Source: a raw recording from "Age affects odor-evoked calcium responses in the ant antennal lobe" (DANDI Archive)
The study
The authors image the antennal lobe of living clonal raider ants (Ooceraea biroi) by volumetric two-photon microscopy and ask whether odour coding differs between young, nurse-like ants (about two weeks old) and older, forager-like ants (about two months old). Ants receive five general odorants, two alarm pheromones (3% or 48% in paraffin oil) or the oil alone.

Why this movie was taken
It is one solvent-control recording of the collection, from a 15-day-old worker (3% session) given paraffin oil, triggered from 2.4 to 7.4 s. GCaMP6s in Orco-positive olfactory sensory axons reports calcium in the glomeruli of the right antennal lobe (up lateral, right anterior). Top row: mean of 4 planes 25-70 µm deep; bottom: 4 planes 85-130 µm deep; other planes are not shown. Left: fluorescence, contrast set separately per row. Right: dF/F against the first 3 volumes (dark grey no change, brighter a rise, black a fall), smoothed. 40 volumes, 1.21 s apart, 0 to 47.18 s; 0.385 µm per pixel. Frames are aligned in x and y only; depth motion and bleaching are uncorrected and can alter brightness.

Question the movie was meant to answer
Does fluorescence in the glomeruli change around the solvent stimulus, and if so where and when, or are any changes better explained by movement or bleaching?

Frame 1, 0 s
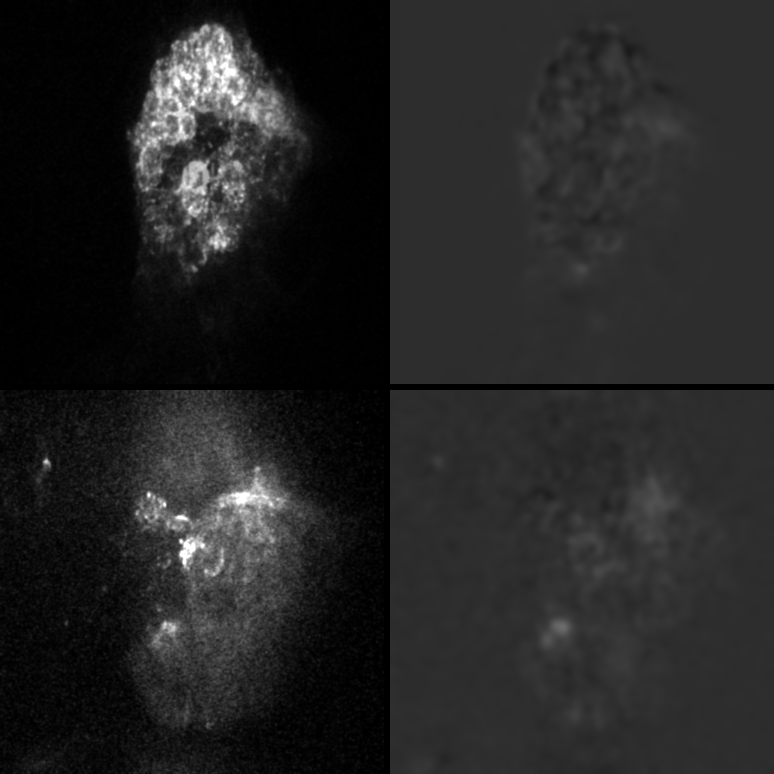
The antennal lobe is the ant's first olfactory relay. Sensory neurons in the antenna generally express one odorant receptor with the co-receptor Orco, and axons sharing a receptor converge on a glomerulus, passing activity to projection neurons and local interneurons. Clonal raider ants have about 500 glomeruli. Odour-evoked spikes open calcium channels in the axon terminals, so GCaMP6s here reports sensory input rather than the lobe's output. Paraffin oil should carry little odour, so this trial tests what the solvent, air-flow change and the ant's own movement contribute.

At 0 s, before the trigger, the terminals show resting fluorescence. In the shallower planes they form tightly packed glomeruli, many with bright rims, around a dim centre that probably has few Orco-positive terminals. Deeper, only a few distinct glomeruli stand out, mostly on the posterior side, while an arched anterolateral band may be incoming axons.

Most of the lobe lies near baseline, on average about 2% above it in the shallow planes, with fine mottling. One deep posteromedial glomerulus is about a quarter above it, with a fainter, diffuse rise anterolaterally. Neither can be a solvent response. Because this volume belongs to the baseline, they mean these places are brighter now than their three-volume average, through spontaneous activity or slight depth motion.

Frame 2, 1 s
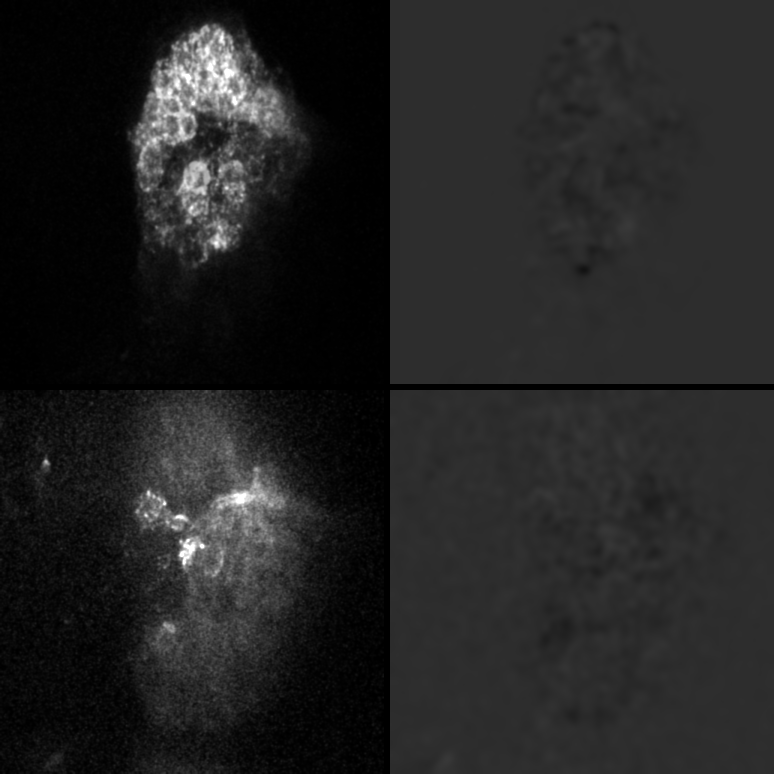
The resting lobe shows no sustained calcium rise, and the apparent activity at 0 s has gone within one volume, still before the trigger. The deep posteromedial glomerulus has dimmed from modestly above baseline to slightly below it, leaving mainly one small bright patch of terminals. The diffuse anterolateral rise has also reversed, and a small spot at the medial edge of the shallow lobe has gone from slightly raised to dark.

A brief spontaneous burst in those axons could fade roughly this fast with GCaMP6s. But separate sites at different depths changed together, and some changed form: the anterior end of the arched band is less distinct, and the ring-shaped glomerulus below it looks narrower. A small depth shift, probably from the ant's own movement, therefore explains the set better than independent firing. The shallow glomeruli otherwise keep their pattern. This sets a caution for later: a one-volume change of this size at these edges is not evidence of a solvent response.

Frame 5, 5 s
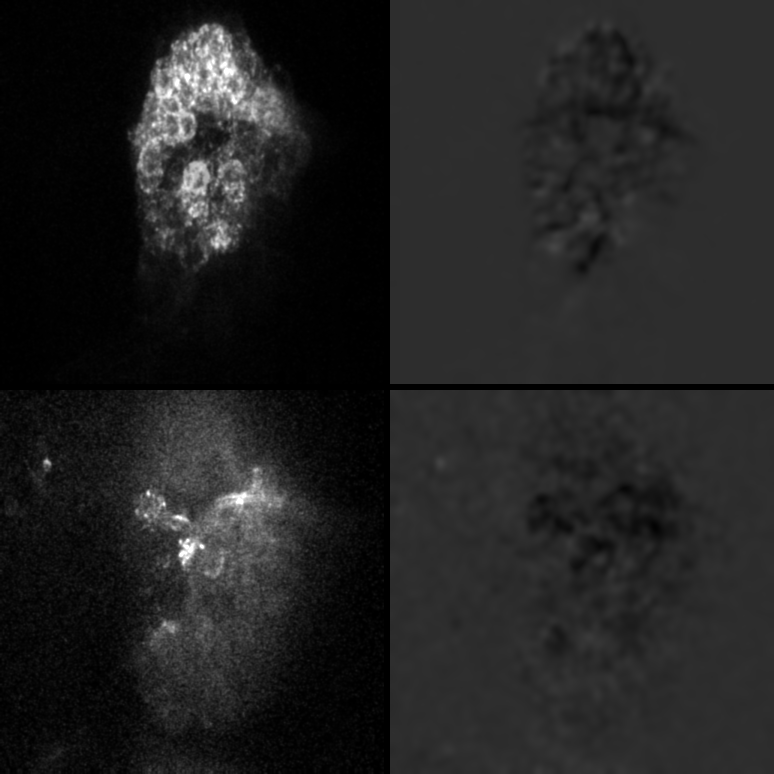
No glomerulus shows a clear rise in sensory calcium in the first two volumes after the solvent trigger. At 4 s mean fluorescence is still close to where it was, within 1% of baseline in the shallow lobe and about 3% below it deeper, no lower than at 2 s. The fall begins at 5 s, by about 5% shallow and 9% deep. Deep losses lie on the arched anterolateral band, the granular posterior glomerulus and the terminals between them. In the shallow lobe, dark streaks sit beside faintly brighter ones, especially posteromedially.

Suppressed spontaneous firing or presynaptic inhibition of the axons could lower GCaMP6s signal. Here, however, structures also change form: the band thins, the small posterior glomerulus flattens and the deep posteromedial one now shows a broader curved edge. Slight brain motion, mostly in depth, is therefore the likelier cause, and bleaching should be smoother and more gradual. The ant may be reacting to the air-flow change, and the timing alone fits that too. But the deep posteromedial glomerulus had already lost its 0 s brightness by 1 s and was at its darkest at 2 s, just as the trigger began; it has since partly recovered, so the instability predates the solvent.

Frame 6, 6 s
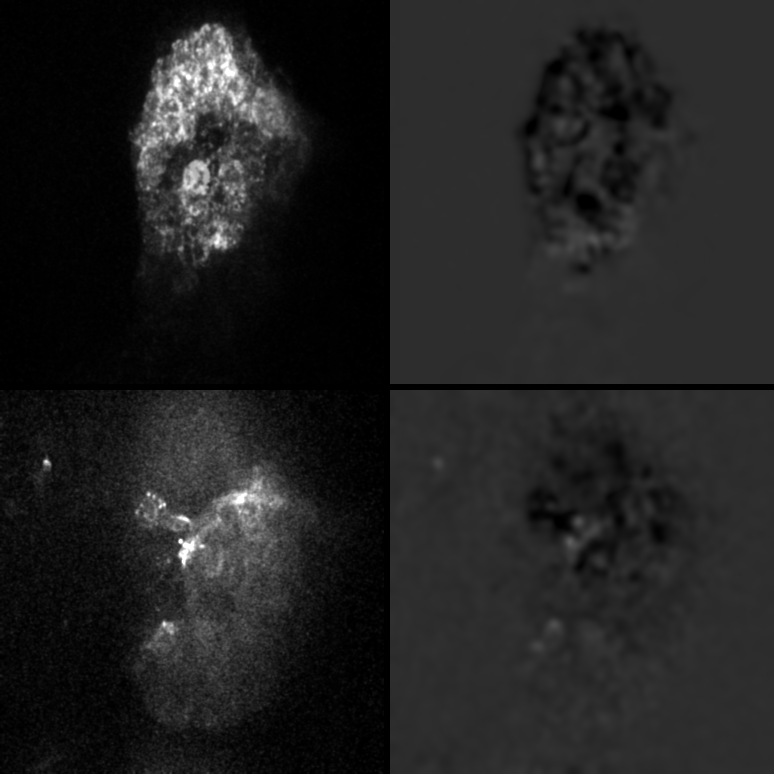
The lobe has moved further in depth while the solvent is still on, and no glomerulus shows a convincing sensory response. The clearest sign is a shallow posterior glomerulus whose rim has fallen well below baseline while its centre stays near or slightly above it, as its crisp ring gives way to granular texture. If its Orco axon terminals are concentrated in an outer shell, a section shifting toward the shell's cap would do exactly this. Presynaptic inhibition could dim the rim, but would not be expected to fill the centre.

The same shift probably explains the dark spot just medial to the bright central glomerulus, which itself persists, and the weak, patchy rise along the medial lobe. Deeper, the arched axon band now runs continuously to the bright terminal cluster, the granular posterior glomerulus has shrunk and dimmed, and the posteromedial one has swung slightly above baseline. Bleaching cannot reveal new structure. Air flow may have made the ant move, but this trial alone cannot show that.

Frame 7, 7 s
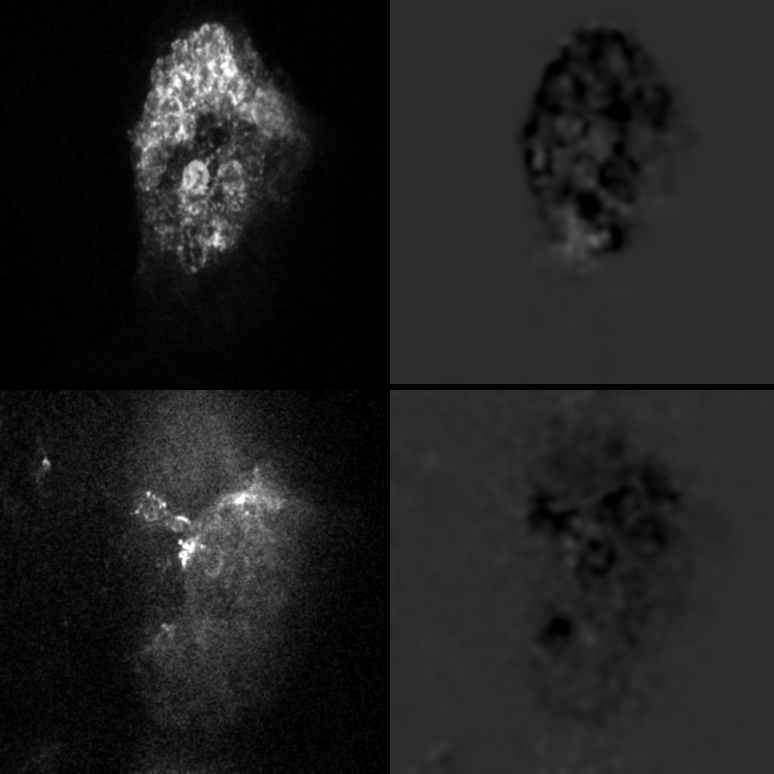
As the solvent period ends, the axon terminals still show no convincing odour response, and the lobe is probably still moving. The deep posteromedial glomerulus has swung from slightly above baseline to well below it in one volume, shrinking from a bright, curved cap to a few faint points. GCaMP6s usually decays too slowly for ending a weak burst to do this, and bleaching would not follow a rise with an abrupt local loss.

At the medial end of the shallow lobe, a loop of terminals has become more distinct, with a rise beside a sharp new loss. That pairing could mimic one glomerulus excited and its neighbour inhibited, but displaced terminals explain it better. A small bright structure outside the lobe, posterior to it, also changes shape and dims, supporting movement. The deep ring-shaped glomerulus darkens along its rim more than at its centre, and the arched axon band dims again; presynaptic inhibition could contribute, but this trial cannot separate it from movement.

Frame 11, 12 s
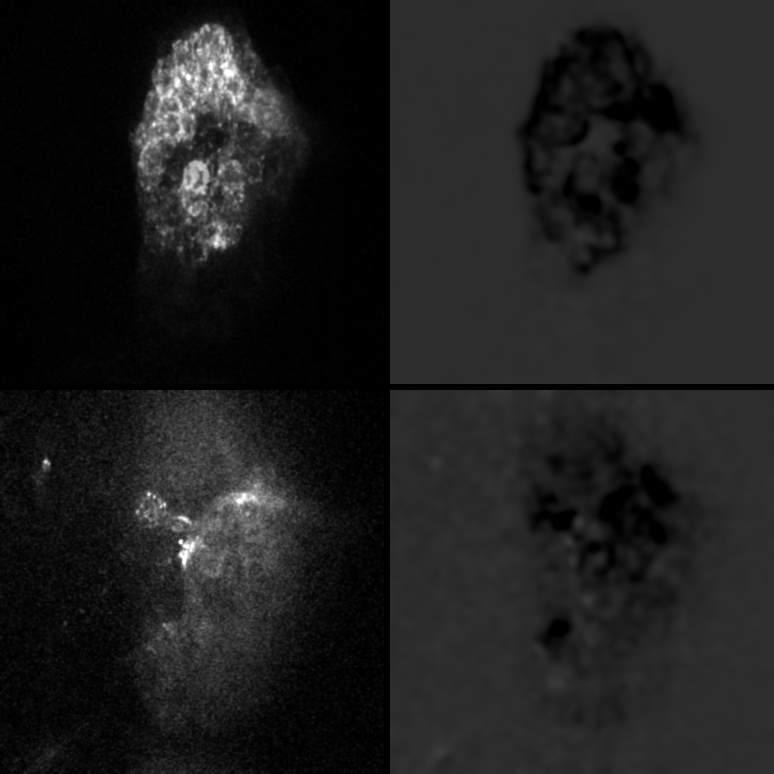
After the solvent period ends, the sensory axons show neither a delayed calcium rise nor a return to baseline; the lobe keeps moving while fluorescence stays low. At 8 s the shallow glomeruli come back almost to their starting pattern and the mottling halves, yet the lobe remains about 13% dimmer, as it was at 7 s. It falls further at 10 s, eases to about 12% below at 11 s and drops to 18% below at 12 s. The rise at the medial end of the shallow lobe is mostly gone by 8 s, too brief and too isolated to count as an odour response.

The deep posteromedial glomerulus nearly recovers at 8 s, then is lost again through 12 s. At 11 s the deep anterolateral terminals and axon band darken strongly while the shallow lobe brightens, so the tissue is probably tilting or deforming as well as shifting in depth. By 12 s the shallow posterior ring and a small ring medial to the bright central glomerulus are sharper, while the medial loop has faded, as expected if different sections are being sampled.

Movement explains these reversals. The even dimming that remains at 8 and 11 s, when the outlines match the start, is less easily put down to position alone: bleaching, a fall in resting calcium or inhibition after stimulus offset could each add to it. Uniform bleaching is limited, because the bright central glomerulus has lost only about 6%.

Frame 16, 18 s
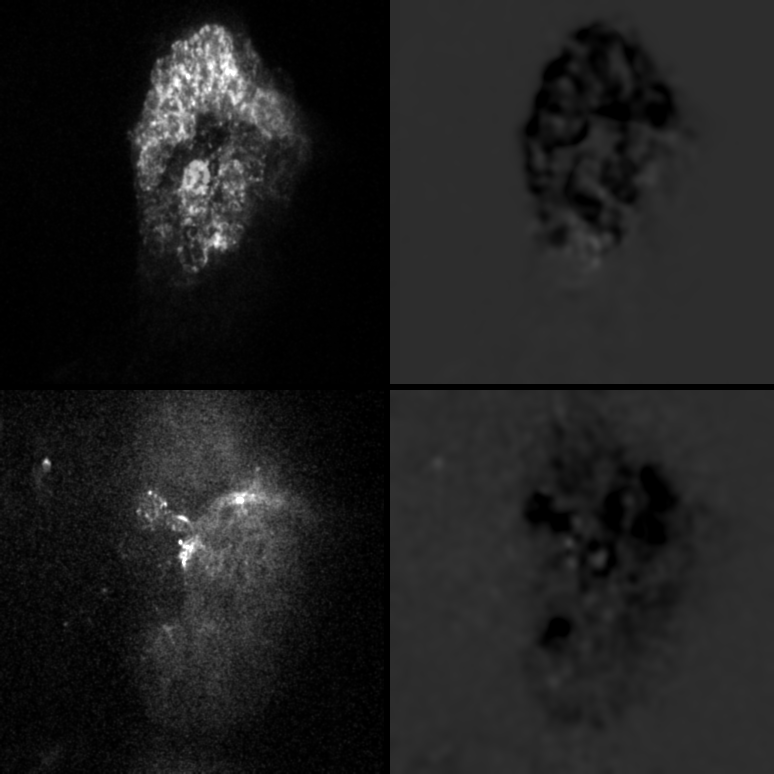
The lobe is still moving more than ten seconds after the solvent ended, and it now returns to a configuration seen earlier. At 18 s the loop of terminals at the medial end of the shallow lobe is distinct again, with a weak rise beside it. This rise appears at 13 s, weakens at 15 s, and varies again before 18 s, while the outermost medial tip is dark at 12, 15 and 17 s but not between. As the loop reappears, the shallow posterior ring turns granular again, as at 6 s. Recurrence without solvent strengthens the movement explanation; repeated spontaneous firing would not rearrange neighbouring glomeruli.

Beneath this wavering, a deficit persists: the deep posteromedial glomerulus stays lost and the anterolateral axon band stays dim, though the shallow loss eases slightly by 18 s. The tissue has probably settled at a shifted average depth. Bleaching may deepen this deficit, and lasting inhibition cannot be excluded, but neither explains its patchiness as well.

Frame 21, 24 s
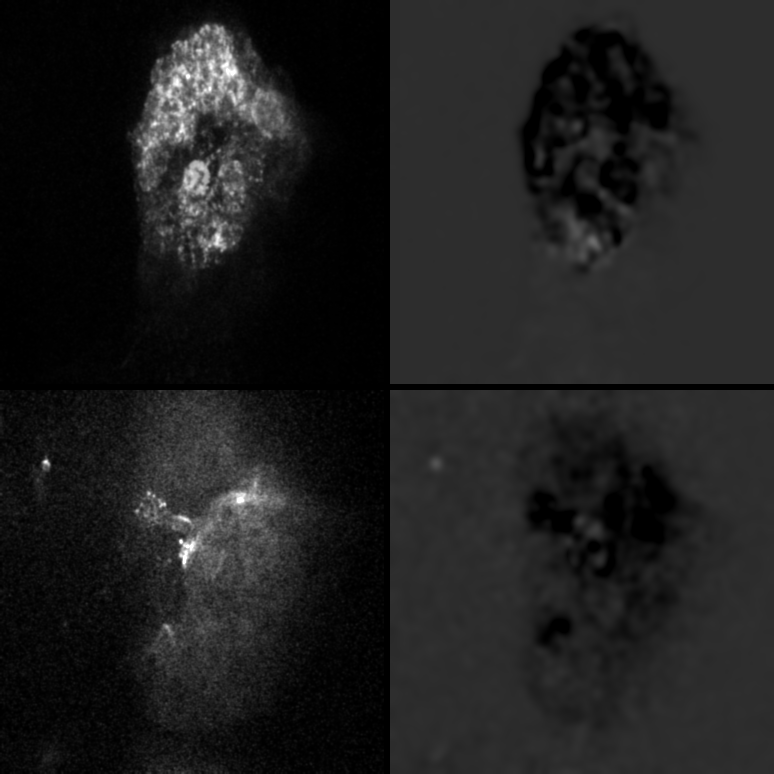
About 17 s after the solvent ended, the lobe makes another abrupt shift, probably in depth, and no glomerulus shows a convincing calcium response. Shallow fluorescence holds about 15% below baseline from 19 to 23 s, with its glomerular pattern close to the starting one by the end, then drops to 19% below at 24 s, most strongly laterally and posteriorly. A steady plateau followed by a one-volume drop is not how bleaching behaves.

The medial rise fades by 22-23 s and returns at 24 s more strongly than at 18 s. It could pass for sensory activation, but the terminals beneath it rearrange: the medial loop breaks into rows of puncta, as if the section had moved from its middle toward its surface. Across the whole shallow lobe the outlines now differ more from the start than at any earlier time. Deeper, the arched axon band again runs continuously to the bright terminal cluster, as at 6 s, and the posteromedial glomerulus has a small curved cap while staying about a quarter below baseline.

So large a rearrangement without solvent favours movement, probably the ant's own, over odour input. Inhibition could contribute, but would not redraw these outlines.

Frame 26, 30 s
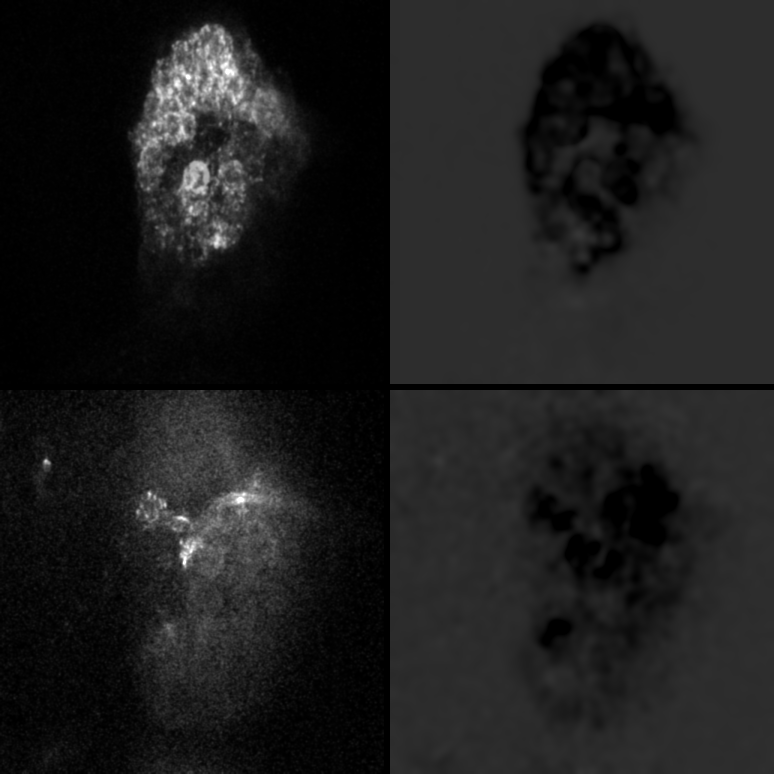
More than 20 s after the solvent ended, the sensory axons still show no convincing calcium response, and the lobe keeps moving before returning toward its earlier sectioning. The medial rise weakens at 25 s, returns at 27 s, then fades unevenly and is gone by 30 s, leaving that end mostly below baseline. Rhythmic body or gut movements, sampled only every 1.21 s, could produce such wavering, but that is a guess.

By 30 s the shallow posterior glomeruli have regained crisp rims, and the deep ring-shaped glomerulus has reopened from a flattened arc into a ring. The posteromedial cap meanwhile blurs into a faint patch. These coordinated changes in form again fit a depth shift better than changed firing.

Yet the sharper rims do not restore baseline: the shallow deficit is broad, and the deep anterolateral loss persists. Bleaching may now contribute more, on top of a lasting displacement; prolonged inhibition remains possible but is not needed.

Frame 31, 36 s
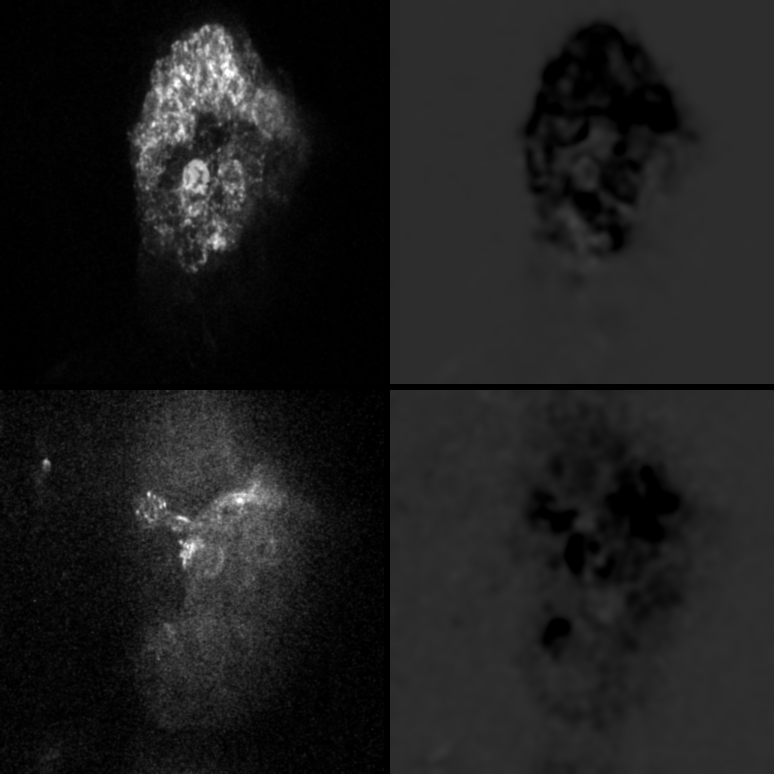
Nearly 29 s after the solvent ended, the lobe is still shuttling between positions, probably in depth, with no convincing calcium response. A rise near the medial end of the shallow lobe builds by 33 s, drops at 34 s, partly returns at 35 s and is weak at 36 s. The outermost tip is dark at 30-31 and 34-35 s but not at 33 or 36 s.

By 36 s the medial loop of terminals is distinct again while the shallow posterior rims become more granular, a local pairing also seen at 6 and 18 s. Deeper, the small ring-shaped posterior glomerulus flattens and the arched axon band stays dim, while the larger ring beside the bright terminal cluster, clear in the first seconds and then almost lost, comes back into view. Its return without any overall rise in calcium signal fits a section moving back through the same glomerulus. Sensory firing would not alternate these outlines together; recurrent body movement probably does.

The lateral shallow deficit eases slightly at 34 s, then deepens again, so bleaching alone cannot set it. The deep anterolateral and posteromedial losses persist, fitting a lasting displacement with some bleaching.

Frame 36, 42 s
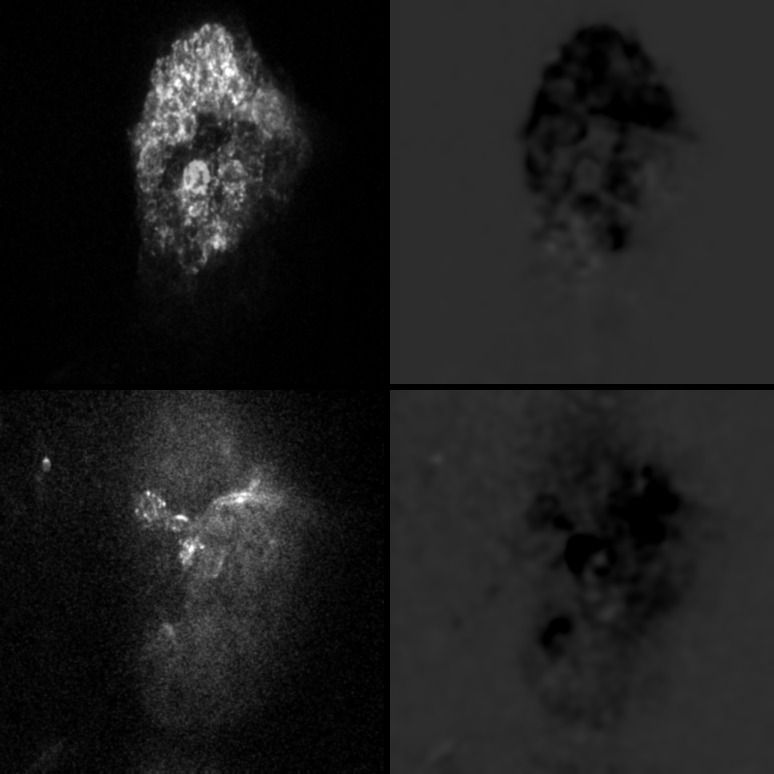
More than 30 s after the solvent ended, the lobe is still moving through its familiar positions, and no glomerulus shows a convincing calcium response. The rise near the medial end of the shallow lobe is faint at 38-39 s, strongest at 40-41 s and diffuse by 42 s. It peaks as neighbouring terminals reach some of their deepest losses, and both weaken together at 42 s. Lateral inhibition could pair excitation with suppression, but by 42 s the medial loop has faded and the shallow posterior rims are crisper, so a depth shift is more likely.

Deeper, the granular posterior glomerulus partly recovers while the loss around the bright terminal cluster spreads, and the larger ring beside that cluster breaks into an incomplete outline. The shallow deficit eases at 39 and 42 s but never clears, while the deep anterolateral and posteromedial losses persist. Movement explains the reversals; lasting displacement plus bleaching probably explains the remainder.

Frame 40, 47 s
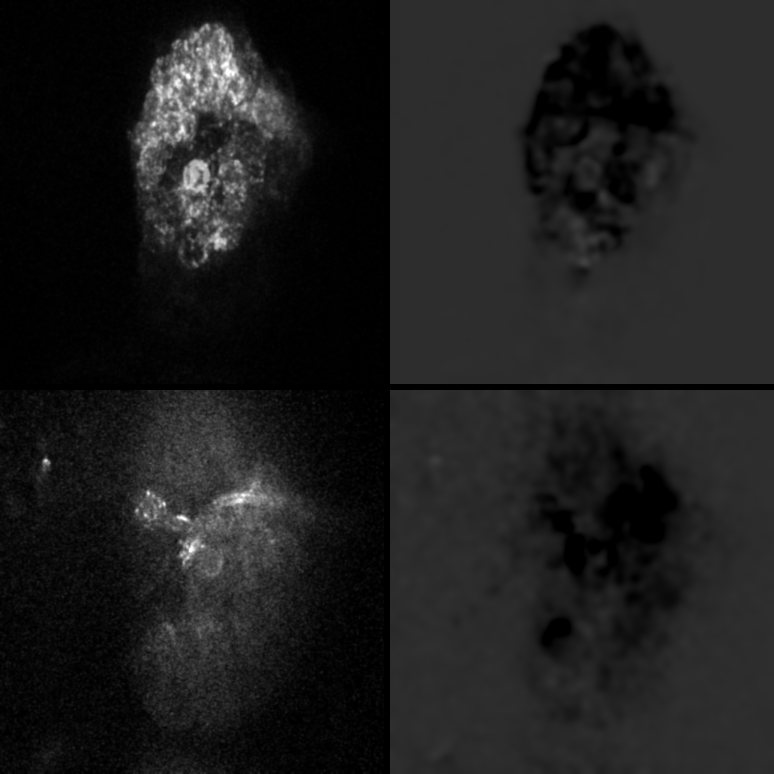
The recording ends with the lobe still moving, almost 40 s after the solvent, and no glomerulus shows a convincing calcium response. The lateral shallow loss deepens by 44-45 s, while a rise near the medial end strengthens through 45-46 s beside a dark medial tip, then becomes patchier at 47 s. By then the medial loop of terminals is distinct again and the shallow posterior rims have turned granular, a local pairing seen at 6, 18 and 36 s. Deeper, the incomplete outline beside the bright terminal cluster has become a smaller, closed ring, the arched axon band has thinned, and the posteromedial glomerulus remains lost. A depth shift redraws these together; firing would not.

Shallow fluorescence ends about 20% below baseline and deep fluorescence about 26% below, but the bright central glomerulus is only 6% down. Across the trial, recurrent movement best explains the reversals. The uneven remaining deficit fits lasting displacement with modest bleaching, though a lasting fall in terminal calcium cannot be excluded. The trial shows no detectable sensory activation by the solvent, although movement could hide a weak response or some inhibition, and one trial cannot show whether air flow made the ant move more.

